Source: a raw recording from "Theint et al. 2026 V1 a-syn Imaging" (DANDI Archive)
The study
Lewy body dementias involve alpha-synuclein aggregates in cortical neurons and impaired visual perception. The authors inject primary visual cortex (V1) of Thy1-jRGECO1a mice with alpha-synuclein pre-formed fibrils, which seed aggregates, or with a control solution, and image the awake mice through a cranial window over the following months.

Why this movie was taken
It is one of many recordings of spontaneous and visually evoked activity, collected to compare the two groups over time. Here an awake, head-fixed mouse faces a black screen 3 months after injection; the file does not say which injection it received. Two-photon imaging, upper layers of V1. jRGECO1a is a red calcium indicator that brightens in neurons and their processes when they fire; it does not report aggregates. Left: fluorescence, fixed contrast. Right: same field, rise above each pixel's 30th percentile in this clip (black 0%, white +66%); faint flickering grain is photon noise. Pixels 1.1 µm, each panel about 0.4 mm wide. Excerpt of a longer recording: 150 frames, 0.4 s apart, each averaging 4 raw frames (10 Hz), so brief events are blurred. Rigidly aligned; motion in depth remains; bleaching uncorrected. View may be rotated or mirrored.

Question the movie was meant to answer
Which cells and processes in this field change in calcium signal without a visual stimulus, when, how often, and are any changes shared between cells?

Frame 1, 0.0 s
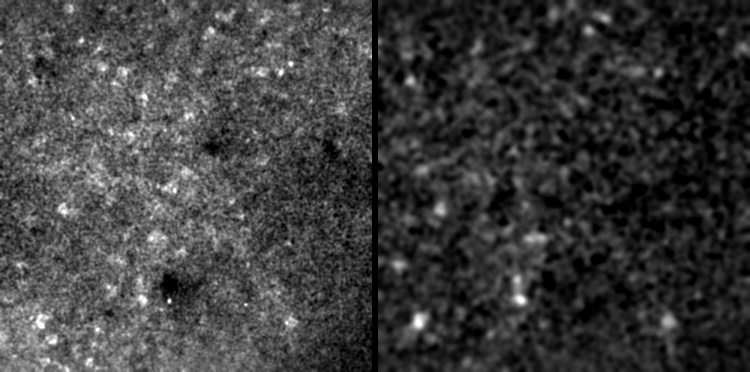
This is the upper visual cortex of an awake mouse, where excitatory pyramidal neurons, the main cells labelled in Thy1 lines, sit in a dense felt of dendrites and axons. When a neuron fires, calcium enters through voltage-gated channels and binds jRGECO1a, which brightens within tens of milliseconds. In V1 of Thy1-jRGECO1a mice the signal halves in only about 0.1–0.2 s once firing stops (PMC6181368), so a spot that stays bright for several frames is probably still spiking. With only a black screen ahead, activity should arise largely from recurrent cortical input and from arousal or movement. Fibril-seeded alpha-synuclein could alter excitability or synapses, but the indicator cannot show aggregates and the injection given is unknown.

At this moment about a dozen compact spots, roughly 10 µm across, stand above their own low baseline, and the neuropil around them is itself raised by roughly 9%. The spots could be small or partly sectioned somata, or thick dendrites crossing the plane. Two lie about 20 µm apart beside a dark, unlabelled gap, probably a blood vessel, with a faint bridge between them; they may belong to one neuron's process or to two neighbours. One frame cannot separate coordinated firing from chance overlap, or show whether these signals are rising or decaying. Many bright resting spots show no rise, so brightness alone does not mean firing.

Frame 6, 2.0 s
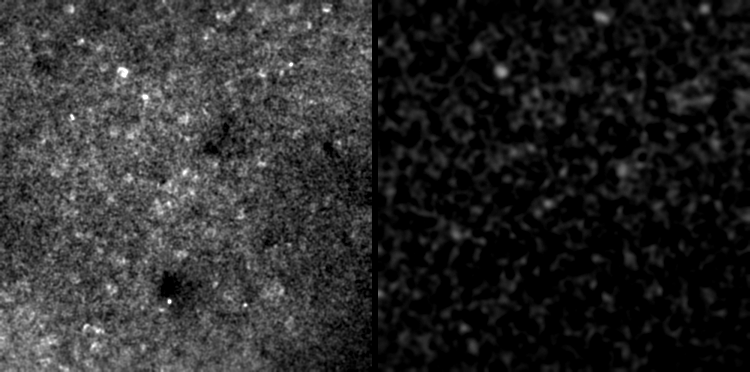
Firing passes between scattered cells while the pooled neuropil signal sinks, recovers and sinks again. The spots raised at the start lose most of their calcium signal within about 0.4 s, as brief firing followed by fast clearance would give. The pair beside the probable vessel dims together, which favours a shared process or common input but does not prove either.

A different spot far from that pair peaks at 0.4 s and fades over about a second, longer than one burst should take to clear, so it probably kept firing. Near the middle of the field, two spots about 80 µm apart flare at 1.6 s and are gone by 2.0 s; one coincidence is weak evidence of coupling. By then another spot has risen, while one near the far edge stays raised through most of the interval, suggesting repeated firing.

Neuropil falls from about 9% to 5% at 0.8 s, returns to 8% at 1.6 s and is near 1% at 2.0 s. The tiny bright points and resting somata keep their contrast through these swings, so they probably report shared input waxing and waning rather than movement in depth.

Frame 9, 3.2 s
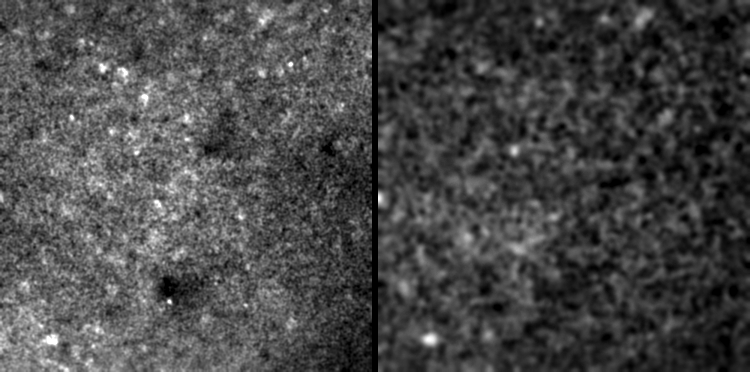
The local network now shifts from isolated firing to a shared calcium rise. Neuropil signal is lowest at 2.4 s, recovers to about 6% at 2.8 s and by 3.2 s is raised by about 13% across most of the field, most strongly around and beside the larger dark gap. Neuropil pools many dendrites and axons, and in mouse V1 its stimulus-independent changes are coherent over at least 200 µm (PMC5519560), so a volley of common recurrent input would look like this. An arousal change is also possible; no behaviour is recorded here to tell which.

A few compact spots rise well above that background at 3.2 s: one far below the central field, one at a side edge and one closer to the middle. They are probably cells or thick processes recruited with the neuropil. An earlier spot flared alone at 2.4 s and was gone by 2.8 s.

The rise is unlikely to be movement in depth. The resting somata, the vessel gaps and the tiny bright points keep their places and contrast from the low to the high frame, and the tiny points do not brighten with the neuropil, which also argues against a change in laser power.

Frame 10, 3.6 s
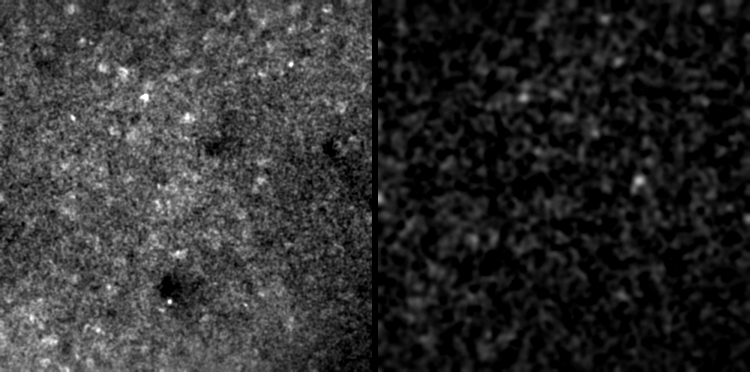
The shared calcium rise is a brief volley: by 3.6 s the neuropil has fallen from about 13% to under 4% across the field, including around the larger dark gap. The compact spots far below the central field and closer to the middle fall with it, while the one at the side edge keeps a weaker signal.

This is the speed expected of calcium clearance once input stops. In V1 of Thy1-jRGECO1a mice the signal halves in about 0.1–0.2 s (PMC6181368), so a 0.4 s step covers two or more half-lives and should remove most of it. The resting somata and the tiny bright points keep their places and contrast across the step, so movement in depth is not needed to explain the loss.

One spot in the far half of the field, between the two upper dark gaps, rises as the background falls. This is good evidence of local firing by a cell or process, partly independent of the pooled signal.

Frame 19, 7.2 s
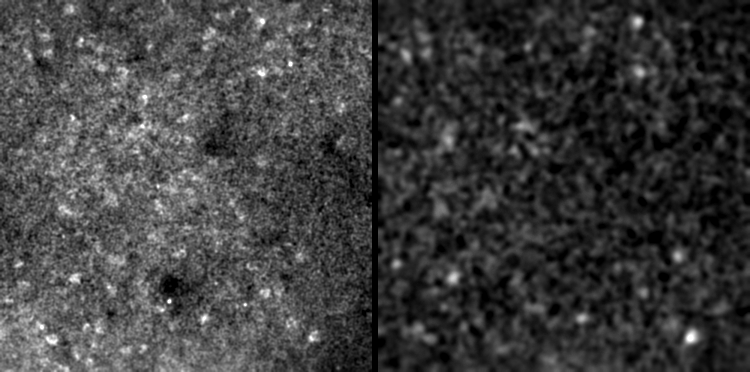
Activity returns as a second field-wide rise in which different cells take part at different times. By 4.4 s the neuropil is recovering from its 4.0 s low, and one cell by the near side edge already fires. From 4.8 to 5.6 s the neuropil holds a plateau near 9%, and two spots about 30 µm apart stay bright throughout, with a fainter bridge between them at first. A signal that outlasts clearance this long means repeated firing rather than a single spike. Their separation suggests two neighbours with common input, although one neuron's processes remain possible.

At 5.6 s a third spot in the same far part of the field and another just above the largest dark gap join them. All have largely faded by 6.0 s, and the neuropil is at its low at 6.4 s.

A third rise starts at 6.8 s, led by a few strongly firing cells: one near the closest edge far from the earlier ones, one in the near half toward one side, and, more weakly, the side-edge cell of 4.4 s again. The first is still bright at 7.2 s as the background reaches 10%. Recurring rises with partly repeating members fit slow shared input or arousal fluctuation.

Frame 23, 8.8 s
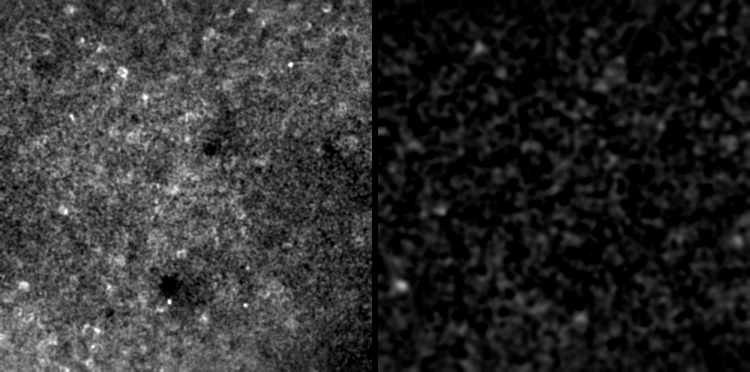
The shared rise peaks near 7.6 s at about 12% and declines over the next second, to about 9, 4 and 3% at successive steps. This stepwise fall is slower than the indicator clears, so input probably wanes gradually instead of stopping.

One neuron gives the clearest firing so far. It is the far cell that joined at 5.6 s: it begins to rise by 7.6 s, is brightest at 8.0 s, about half as raised at 8.4 s and near baseline by 8.8 s. A ring remains there, as expected of a soma whose nucleus excludes indicator. Because the cell stays in view as its calcium falls, a burst followed by clearance explains this well.

Other cells follow different courses: the strongest spot of 7.2 s is gone by 8.0 s, while an adjacent far pair, the one active around 5 s, stays weakly raised through 8.0 s. A cell about 105 µm beyond the largest dark gap flashes at 8.0 s only. Two spots toward one side flare at 7.6 s, vanish, then return together at 8.8 s, one only faintly. The brighter of the two is the side-edge cell of 4.4 and 6.8 s, so it fires repeatedly; they may share input.

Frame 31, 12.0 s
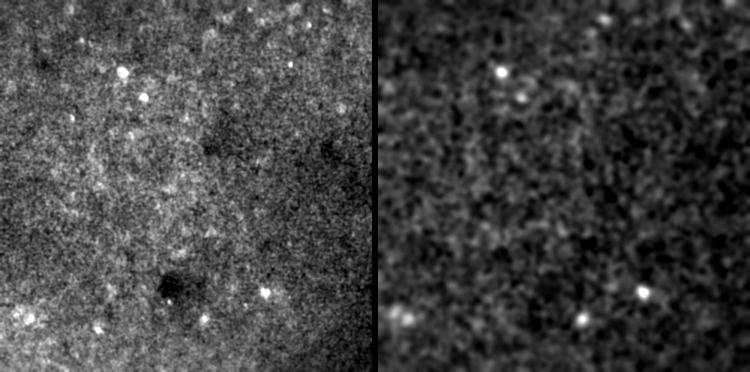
Two smaller rises pass, near 9.6 s (8%) and 11.2 s (6%), before a stronger field-wide calcium rise begins and several neurons fire strongly with it. Between them activity is scattered: a central spot flares at 9.2 s, and one at the far edge is bright at 10.0 s, weaker at 10.4 s and gone by 10.8 s, then faintly back at 11.2 s. That course fits firing followed by clearance and a weaker second burst.

The cell beyond the largest dark gap that flashed at 8.0 s starts rising at 11.2 s, stays raised at 11.6 s when the neuropil has sunk again, and is brightest at 12.0 s. By then neuropil is at 11%, and a ring-shaped soma, the cell that fired at 8.0 s in the far field, has become a bright filled spot after a smaller rise at 11.2 s. A neighbour about 35 µm away rises less, and others brighten near the closest edge, one of them about 50 µm from the gap. Shared recurrent input or arousal could recruit them together, while the early cell shows that recruitment is not strictly simultaneous.

The ring probably fills because bright cytoplasm swamps its dim nucleus, since resting outlines around it hold their places.

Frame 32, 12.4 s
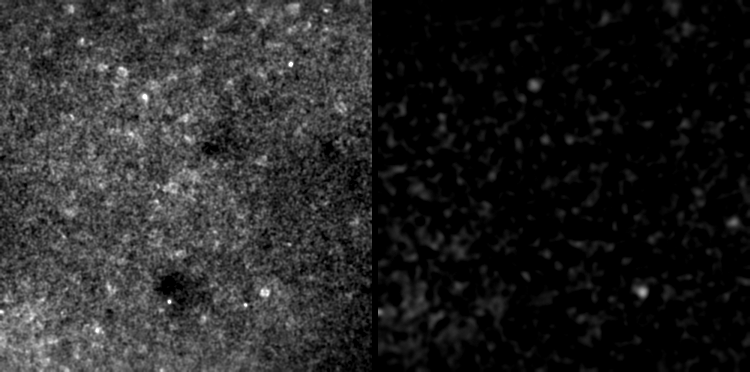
The shared calcium rise ends within one 0.4 s step, while individual cells follow different courses. The neuropil drops from about 11% to its low level almost everywhere, with only a faint remnant toward the near corner. The strongly active far cell loses nearly all its signal and shows a ring-shaped soma again. Its neighbour stays bright in raw fluorescence but is no longer above its own baseline.

The cell beyond the largest dark gap, which had led the rise, also changes from a filled spot to a ring, yet stays clearly raised. Because the indicator should have cleared most of its signal in this time, the cell has probably fired later spikes; a nearby cell raised at 12.0 s has faded. A weak new spot about 40 µm from the far cell could be a different cell firing.

The indicator halves in about 0.1–0.2 s in these mice (PMC6181368), so an abrupt end of input would give a one-step loss like this. The resting somata and tiny bright points stay in place across it, so clearance explains it without movement in depth.

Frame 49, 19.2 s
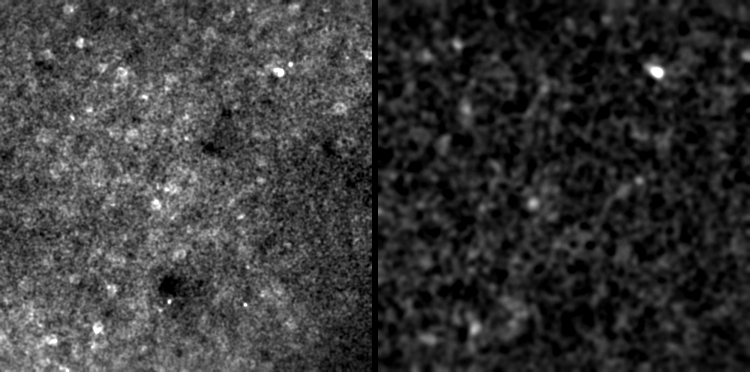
One neuron fires repeatedly, largely out of step with the surrounding network. The cell beyond the largest dark gap is bright again at 13.2 and 13.6 s, near baseline at 14.4 and 14.8 s, then raised from 15.2 to 17.6 s, brightest near 15.6 s while the neuropil is low, and gone by 18.4 s. A signal lasting more than 2 s must come from continued spiking, since the indicator clears far faster.

Neuropil peaks modestly at 14.0 and 15.2 s (about 6%), with a trough at 14.8 s, is low from 15.6 to 17.2 s, and is raised again from 18.0 to 19.2 s. A cell about 50 µm from the gap, already active at 12.0 s, fires with two of these rises, strongly at 15.2 s and again at 18.0–18.4 s, so some cells do follow the pooled signal. Others change within the last rise: a central spot bright at 18.0 and 18.4 s is gone at 19.2 s, when another about 25 µm away is raised.

A far cell, one of the pair active around 5 s, begins to rise at 18.4 s and is strongest at 18.8 and 19.2 s. A thin line about 60 µm long also rises faintly at 19.2 s, possibly a dendrite or axon carrying calcium along its length.

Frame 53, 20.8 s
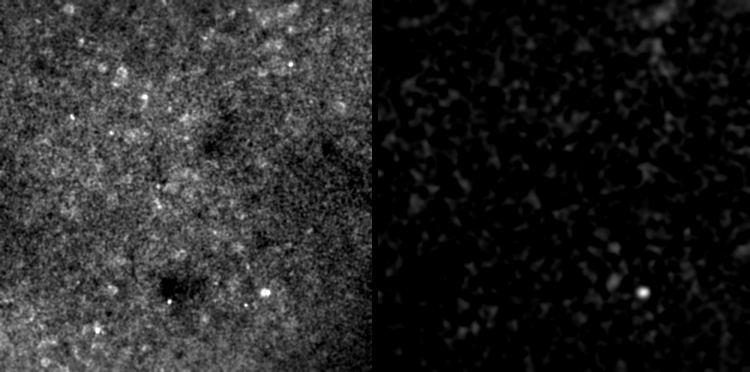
The shared rise ends while one familiar neuron fires on its own. The neuropil holds at about 5–6% through 19.6 and 20.0 s, then falls to its low level in one step at 20.4 s, as input that stops and an indicator that clears quickly would give.

The far flare stays bright at 19.6 s but gives way to a weaker, more diffuse patch at 20.0 s. Its firing has probably stopped, and neighbouring somata or its own dendrites may supply the patch. The thin line is gone by 19.6 s, so its signal was brief.

The cell about 105 µm beyond the largest dark gap, quiet since 18.4 s, is bright again at 20.0 s and still raised at 20.8 s. It flashed at 8.0 s and fired in bouts from 11.2 to 17.6 s, so this is another bout from one persistently active neuron. It sustains its firing after the pooled signal has gone, which supports activity that is partly independent of the network. A fainter partner about 30 µm away rises at 20.4 s, perhaps a delayed neighbour or another part of the same neuron.

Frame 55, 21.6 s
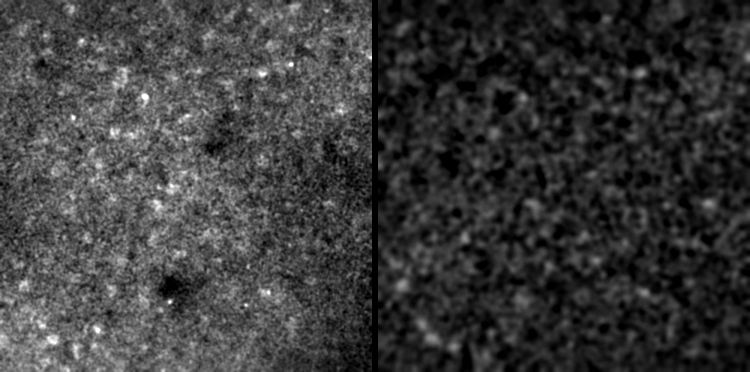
The lone cell stops firing and clears its calcium while the surrounding network enters another shared rise. It is slightly weaker at 21.2 s and close to its own baseline by 21.6 s, leaving a dim profile in raw fluorescence. The tiny point beside it persists, so calcium clearance after about 1.2 s of firing is likelier than loss of focus. Its fall as the pooled signal rises again argues for partly independent firing. Its fainter partner is gone by 21.2 s.

The neuropil builds in two steps, to about 4% at 21.2 s and 8% across nearly the whole field at 21.6 s. This gradual onset fits growing shared input or arousal. Participation is brief and shifting: two far cells or processes flare at 21.2 s and largely fade by 21.6 s, when a different one about 60 µm from one of them is modestly raised. Several weak spots near the closest corner also rise, perhaps neighbours with common input or parts of one process.

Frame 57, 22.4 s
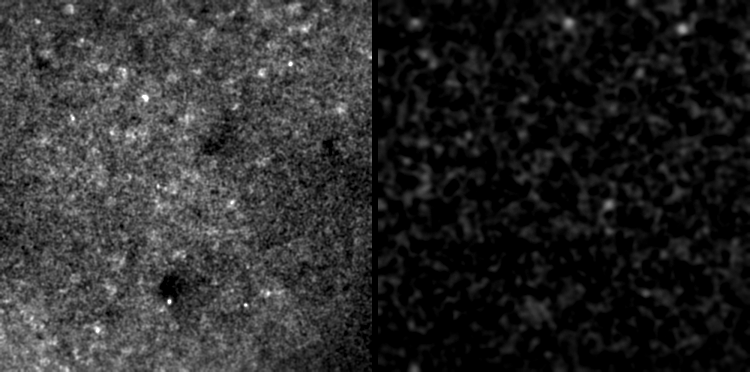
The shared calcium rise winds down over about 0.8 s while individual cells keep firing on their own schedules. The neuropil falls from about 8% to 5% at 22.0 s and is below 2% almost everywhere by 22.4 s, a graded fall compatible with waning input followed by clearance. The corner spots raised at 21.6 s go with it, as they would if the same input had driven them.

The lone cell that went quiet at 21.6 s flares again at 22.0 s and is near baseline by 22.4 s. The tiny point beside it stays in view, so this is a second, shorter burst.

A spot between the two larger gaps also rises at 22.0 s and weakens by 22.4 s. Along the far edge, one spot strengthens from 22.0 s and another, about 120 µm away, appears at 22.4 s; this staggered onset suggests separate recruitment.

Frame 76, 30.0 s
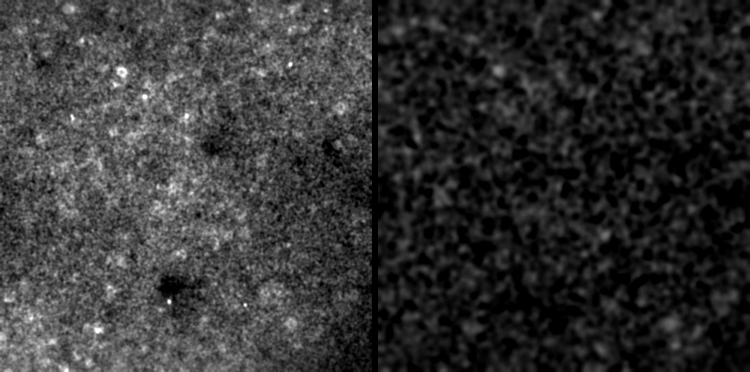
The network falls to its quietest point so far, then passes through several modest shared rises with different neurons taking part. A small rise at 22.8 s fades, two isolated spots are active at 23.6 s, and at 24.0 s neuropil and cells are silent together. Neuropil then peaks near 24.8 s (7%), dips at 25.6 s, peaks again at 26.4–26.8 s (5–6%), is mostly low from 28.0 to 29.2 s and reaches about 5% at 30.0 s. Repeated waves of this length fit shared input or arousal.

At 24.8 s a far-corner cell and one near the closest edge flare strongly. The latter has a resting profile visible before and after, which favours firing. Both have faded by 26.4 s, when the cell about 50 µm from the largest dark gap, active at 12.0, 15.2 and 18.4 s, is brightest. It stays bright at 26.8 s, weakens at 27.2 s and is gone by 27.6 s, so it fired for about a second and has now joined several of the rises.

At 28.8 s a soma-sized spot that fired near 7 s rises almost alone against low neuropil, and does so again at 29.6 s. By 30.0 s it has faded and a far ring-shaped soma is modestly raised with the neuropil.

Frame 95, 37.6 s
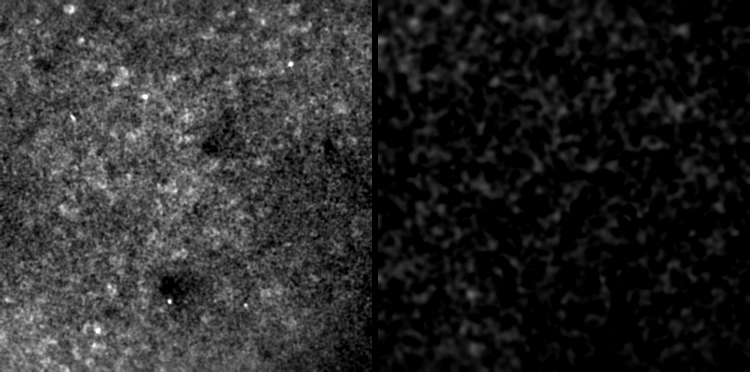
The network passes through three shared calcium rises, near 32.4 s (8%), 34.8 s (10%) and 36.8 s (8%), and cells join them selectively. A soma-sized cell in the middle third of the field, toward one side, flares at 31.2 s with the neuropil only slightly raised, and is still up when neuropil brightens across the field at 32.4 s. It is the cell that fired at 7.6 s. Spots near the closest edge active at 31.2 s have mostly given way to others near the far edge and one side edge.

Neuropil is silent at 33.2–33.6 s. At 34.4 s, before the second rise peaks, a spot beside the largest dark gap and another at a side edge flare; the rise itself is over by 35.2 s. A closest-edge cell then fires almost alone at 35.2 and 35.6 s.

The third rise spans 36.4 to 37.2 s and ends in one step at 37.6 s. The middle-third cell fires most strongly here, at 36.8 and 37.2 s, so it has joined two of the three. The far ring-shaped soma raised at 30.0 s brightens at 36.4 and 37.2 s, yet was visible but not raised at 32.4 s, so shared input does not recruit it every time.

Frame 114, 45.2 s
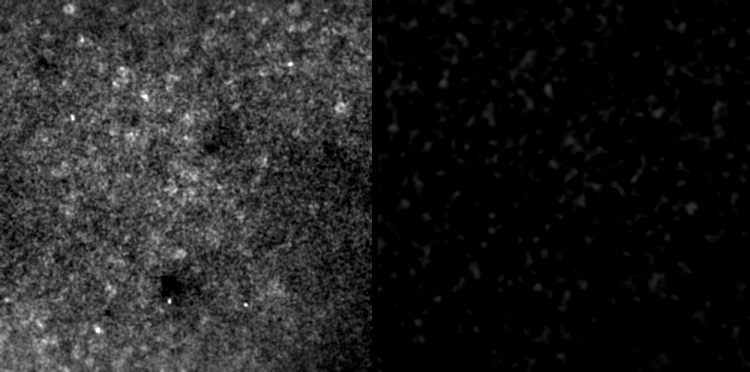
The network goes through shared calcium rises that weaken, with quiet spells between, again with changing cells. At 38.8 s neuropil rises unevenly, by about 8% between the largest dark gap and one side edge but hardly at all in the opposite far corner; the rise peaks more evenly at 39.2 s (7%) and is gone by 40.4 s. An uneven start would fit local recurrent input that then spreads or joins a wider volley.

Two far-edge cells or processes are raised at 38.8 s. At 39.2 s the far-corner cell that fired at 24.8 s flares again. By 40.0 s the brightest is another far-edge cell, about 40 µm from one of the first, with a weaker one near the closest edge. A small rise at 41.2 s (4%) is over within 0.4 s, and at 41.6 s a different far pair, about 60 µm apart, is raised against quiet neuropil, so its firing does not need a field-wide rise.

Neuropil reaches about 5% at 44.0 s with a few scattered spots. By 45.2 s no cell stands out and the neuropil is near its lowest, so the network's silence is shared as well as its activity.

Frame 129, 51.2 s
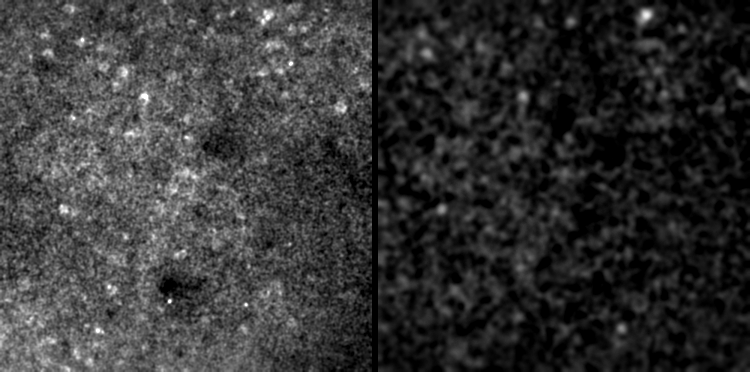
The network passes through two main shared calcium rises, and in both the two halves of the field differ in timing. Two soma-sized spots flare at 46.0 s before the first rise, which peaks at 46.8 s (6%). At 47.2 s neuropil is still raised by about 8% in the near half but only 1% in the far half, and it is low by 48.0 s. A faint rise at 49.2 s is mostly in the far half. The second main rise starts in the near half at 50.4 s, leads there at 50.8 s and is about even, near 5%, by 51.2 s. Locally varying recurrent input could do this, though tilt of the tissue in depth cannot be fully excluded.

Individual cells give firmer evidence. A far soma flares strongly at 46.8 s, is weaker at 47.2 s and near baseline by 48.0 s, though its profile stays visible, so firing then clearance is likely. A resting bright spot about 35 µm away is weakly raised at 48.0 s and more strongly at 51.2 s. Another, toward the far corner, is already raised at 50.4 s, before the latest rise peaks. The cell by the near side edge fires again at 50.8 s. The strongest flare, at the far edge, grows from 50.8 to 51.2 s.

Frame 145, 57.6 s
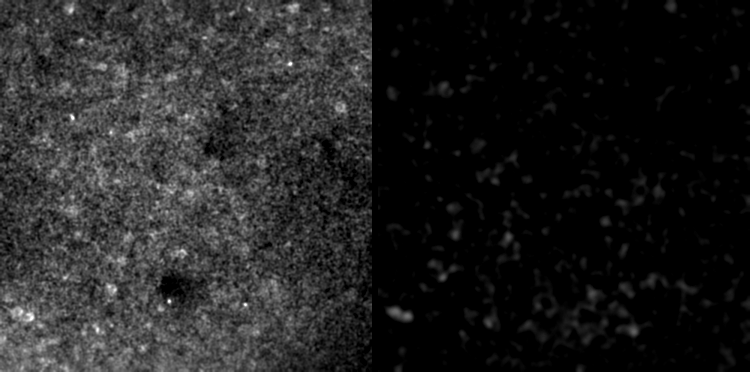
The network gives its most widespread recruitment of the recording so far. At 56.0 s neuropil jumps from about 3% to 10%, and some 16 soma-sized spots across the whole field, up to 400 µm apart, flare in the same 0.4 s frame. About eleven stand out at 56.4 s and most are gone by 57.2 s, so this is a brief common burst.

The resting outlines also change at 56.0 s more than at any earlier time, so the tissue probably moved in depth. The plane stays somewhat altered afterwards, yet the bright spots vanish, which points to firing and not just new cells coming into view. Movement and arousal together are a plausible cause: spontaneous body movements are reported to drive activity in mouse V1 (PMC10620084). No behaviour is recorded to show it.

Before this, neuropil rises weakly at 53.2 s and 54.8–55.6 s. A far soma fires at 53.2 s, is unraised at 54.4 s, fires more strongly at 54.8 s and fades by 55.6 s. A cell toward one side is raised at 53.2 s and again in the burst.

At 56.8–57.2 s a closest-corner cell flares very strongly, staying bright after the neuropil falls at 57.2 s. A faint adjacent pair there at 57.6 s is its remnant.

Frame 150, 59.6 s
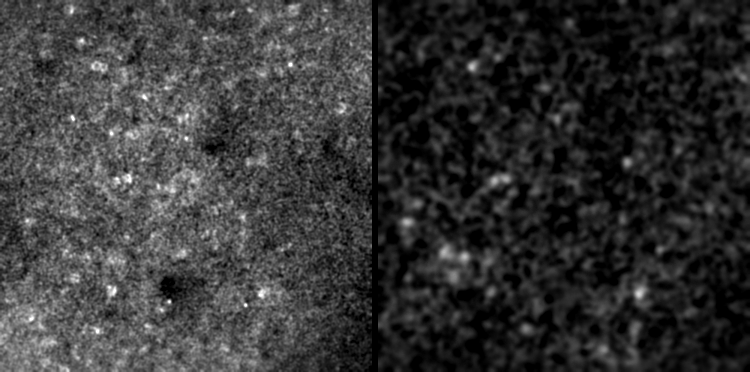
The network leaves its quiet state and builds a shared calcium rise over about 1.2 s, after two cells have fired largely by themselves. Neuropil is near its low at 58.0 and 58.4 s, begins rising at 58.8 s, and by 59.6 s is raised by about 6% across the field. This graded build-up fits growing recurrent input or arousal. Some ring-shaped somata differ from those seen before the movement at 56.0 s, so the plane is probably still slightly shifted.

One spot flares at 58.0 s and is gone by 58.4 s. A cell at the same place fired at 13.6 s and took part in the burst at 56.0–56.4 s, so renewed firing is likely. A cell about 65 µm from the largest dark gap flares at 58.8 s and returns to baseline by 59.2 s while staying visible.

As the neuropil rises, a side-edge spot and an elongated central pair brighten over two frames, the latter perhaps one process. A small cluster strengthens beside them, and at 59.6 s the neuron beyond the largest dark gap, which fired in bouts up to 22.0 s, brightens again. Recruitment is again selective; the clip ends before this rise resolves.

